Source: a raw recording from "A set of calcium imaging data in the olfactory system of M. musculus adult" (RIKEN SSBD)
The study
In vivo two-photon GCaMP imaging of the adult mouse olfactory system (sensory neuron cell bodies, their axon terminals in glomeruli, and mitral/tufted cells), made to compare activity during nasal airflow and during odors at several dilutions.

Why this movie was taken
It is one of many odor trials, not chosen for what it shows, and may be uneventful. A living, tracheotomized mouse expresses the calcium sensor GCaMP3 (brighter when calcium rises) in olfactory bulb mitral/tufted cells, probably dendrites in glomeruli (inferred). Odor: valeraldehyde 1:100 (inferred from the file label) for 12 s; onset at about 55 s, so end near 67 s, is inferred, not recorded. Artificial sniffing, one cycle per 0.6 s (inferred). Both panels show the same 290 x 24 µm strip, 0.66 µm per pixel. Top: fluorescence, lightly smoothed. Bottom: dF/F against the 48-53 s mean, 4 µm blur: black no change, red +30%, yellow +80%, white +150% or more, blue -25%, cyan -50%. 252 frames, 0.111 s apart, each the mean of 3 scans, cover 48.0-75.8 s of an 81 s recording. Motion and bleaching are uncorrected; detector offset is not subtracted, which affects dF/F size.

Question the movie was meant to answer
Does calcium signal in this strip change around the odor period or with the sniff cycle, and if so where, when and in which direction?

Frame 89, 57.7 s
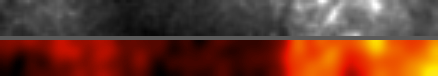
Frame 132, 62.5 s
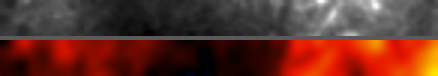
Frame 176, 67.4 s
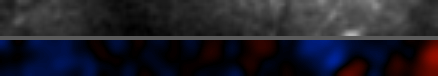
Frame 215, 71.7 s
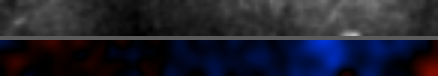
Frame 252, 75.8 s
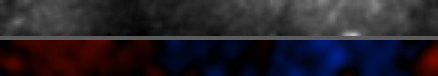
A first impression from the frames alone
The resting sniff rhythm nearly vanishes after odor and returns slowly in only one glomerulus. Seen: after odor the level stays about 5-10% low, and 10-15% low on the streak. The swing drops from 4-5% either side of the mean to about 1% or less, then reaches about 1.6% by 75.8 s. The fainter neuropil keeps its own swing, and the notes report the same in three repeats. Inference: a strong odor may leave this glomerulus's sensory axons adapted, or its tufts inhibited, so that airflow no longer drives it for many seconds. That would be a glomerulus-specific loss of airflow sensing after odor. Depth shift and blood absorption could lower the level but do not easily remove the rhythm.

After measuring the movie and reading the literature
Sniff rhythm goes silent after a strong odor
In four of four trials at one spot in one mouse's smell centre, the small calcium rhythm that follows each sniff of air vanished for about two seconds after a strong odor and was about half back or less nine seconds later, while a neighbouring patch kept roughly half to all of its rhythm.

First, what could not be tested: blank trials, other odors or animals, sensory axons, odor-free air and a calcium-insensitive marker. Cause and site are therefore inference, and the finding covers one patch in one field.

What is seen. Before odor, the right-hand neuropil brightens and dims once per artificial sniff. Valeraldehyde raises its level and enlarges the swing. When odor ends, near 67 s, the swing does not return to its resting size; in 4 of 4 trials it disappears. Locked amplitude falls from 6.36±0.29% to 0.16±0.20% at 67.9-69.7 s and is 2.84±0.17% at the end, 42-50% of its start in each trial. No pre-odor window was below 4.6%, and an injected 2% rhythm was recovered. The level is also low, below former troughs on the streak, suggesting that steady activity is missing too.

Artefacts. Registration changes nothing. Dimming would scale level and swing together, but the relative swing falls tenfold. Averaging of scans is the same throughout, and single trials agree. Against this, the right-hand image pattern changes modestly in the silent window (correlation 0.94-0.97), so a local focus change is unlikely but not excluded.

Airflow probably continued: the left patch kept more of its rhythm than the right in 4 of 4 trials and was fully back at 71.5-73.3 s, when the right was at 26-35%.

What goes against the first reader. The effect is uneven, not confined to one glomerulus. The left patch dips, variably. The middle strip loses its small rhythm, perhaps partly by scattered light. Stronger odor response did not predict greater loss along the strip.

Explanation. Strong odor probably leaves this patch without its normal sniff-driven excitation for seconds. Adapted sensory input leads (about 0.5), because prolonged odor is known to depress glomerular responses peripherally (PMC4585128). Inhibition or after-hyperpolarisation of the tufts is not excluded. Nor is the resting rhythm shown to be mechanical: its phase is within 0.09-0.12 cycle of the odor response, so traces of odor might drive it, making this ordinary odor adaptation.

Sources. The record is silent; the probable paper, Iwata et al. 2017, was not readable, and its Figure 5 or S5 may show these trials. What remains new against PMC4585128 is the loss of the between-odor sniff rhythm in the first seconds, unequal between neighbours. It is real and repeatable here, but most likely a fresh instance of known adaptation.

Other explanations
1. Airflow weakens at odor offset. For: the left patch also dips in 3 of 4 trials at once, and in the fourth later. Against: left exceeds right in 4 of 4 in every window and is back to 0.97-1.30 while the right is 0.26-0.35. Left phase returns near its pre-odor value (within 0.08 cycle, one window 0.15). Sole cause 0.03; partial early contribution 0.15.
2. Motion or focus. Sideways shifts under 1 px; registration leaves amplitudes unchanged. Against my reading: the right-hand image pattern correlates 0.94-0.97 with its pre-odor image in the silent window (0.99-1.00 before odor), and the left 0.99. This may be streak dimming plus the brighter edge, but a local depth change is not directly excluded. The blob, a few pixels high at the border, stays within about 5% in the silent window and reaches -8% late in one trial. 0.05.
3. Blood absorption or bleaching scales level and swing alike; relative swing still falls tenfold. Sole cause 0.01; may lower the level.
4. GCaMP3 nonlinearity at low calcium. Contributor 0.4; sole cause 0.05.
5. Resting rhythm driven by traces of odor in the air, so this is plain odor self-adaptation. Right-patch phase differs from its odor phase by only 0.09-0.12 cycle (left 0.31-0.39), and the returning rhythm sits up to 0.1 cycle towards the odor phase. Compatible, not proven. 0.35.
6. Inhibition of tufts within the bulb: 0.3.
Rivals 5 and 6 overlap with the site question, so these numbers do not sum to one.

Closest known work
NEAREST OPENED: PMC4585128. 30 s of odor lowers later odor responses of GCaMP2 glomeruli to about 70% at 1 min, recovering by 6 min, with the response to nerve stimulation intact, so the site is peripheral. Same: after-effect of prolonged odor in single glomeruli. Differs: it tests odor responses from 30 s to 1 min on. Left as new: loss of the resting, between-odor sniff rhythm in the first seconds, unequal between neighbouring patches.
PMC13116878 (opened): basal glomerular activity depends partly on airflow; no rapid post-odor loss in the passages read.
PMC7378796 (opened): sniff locking; post-odor period not treated in the passages read.
PMC6597857 (opened): artificial inhalation; clean-air responses rare; small transients after odor attributed to incomplete clearance, the opposite sign.
PMC8369031, PMC4672005, PMC5719977, PMC3610170 (opened; passages only): adaptation and sniff-locked activity, no matching result seen.
PMC3761593 (tried, a check, not open): Patterson et al. 2013, "odor afterimage"; title only, and it may cover post-odor activity.

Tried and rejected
Rigid registration does not restore the rhythm. Rhythm moved to another frequency: none found up to 3.4 Hz. Proportional dimming: no, tenfold loss relative to current mean. Saturation: about 1% of right-half pixels early in odor, none before or after in the trials printed. Chance weak window: pre-odor minimum 4.6%. Odor-decay contamination of the first window: a later 1.2 s window agrees. Display and averaging: each frame averages 3 scans (0.11 s of a 0.6 s cycle) before, during and after odor, and the same pipeline shows the rhythm before odor and in the left patch afterwards, so averaging, smoothing or excerpting cannot remove it in one place and period; cross-trial averaging is not responsible either, since single trials agree. The excerpt does end before recovery. Odor response size does not predict loss along the strip. Ten searches found no matching report.

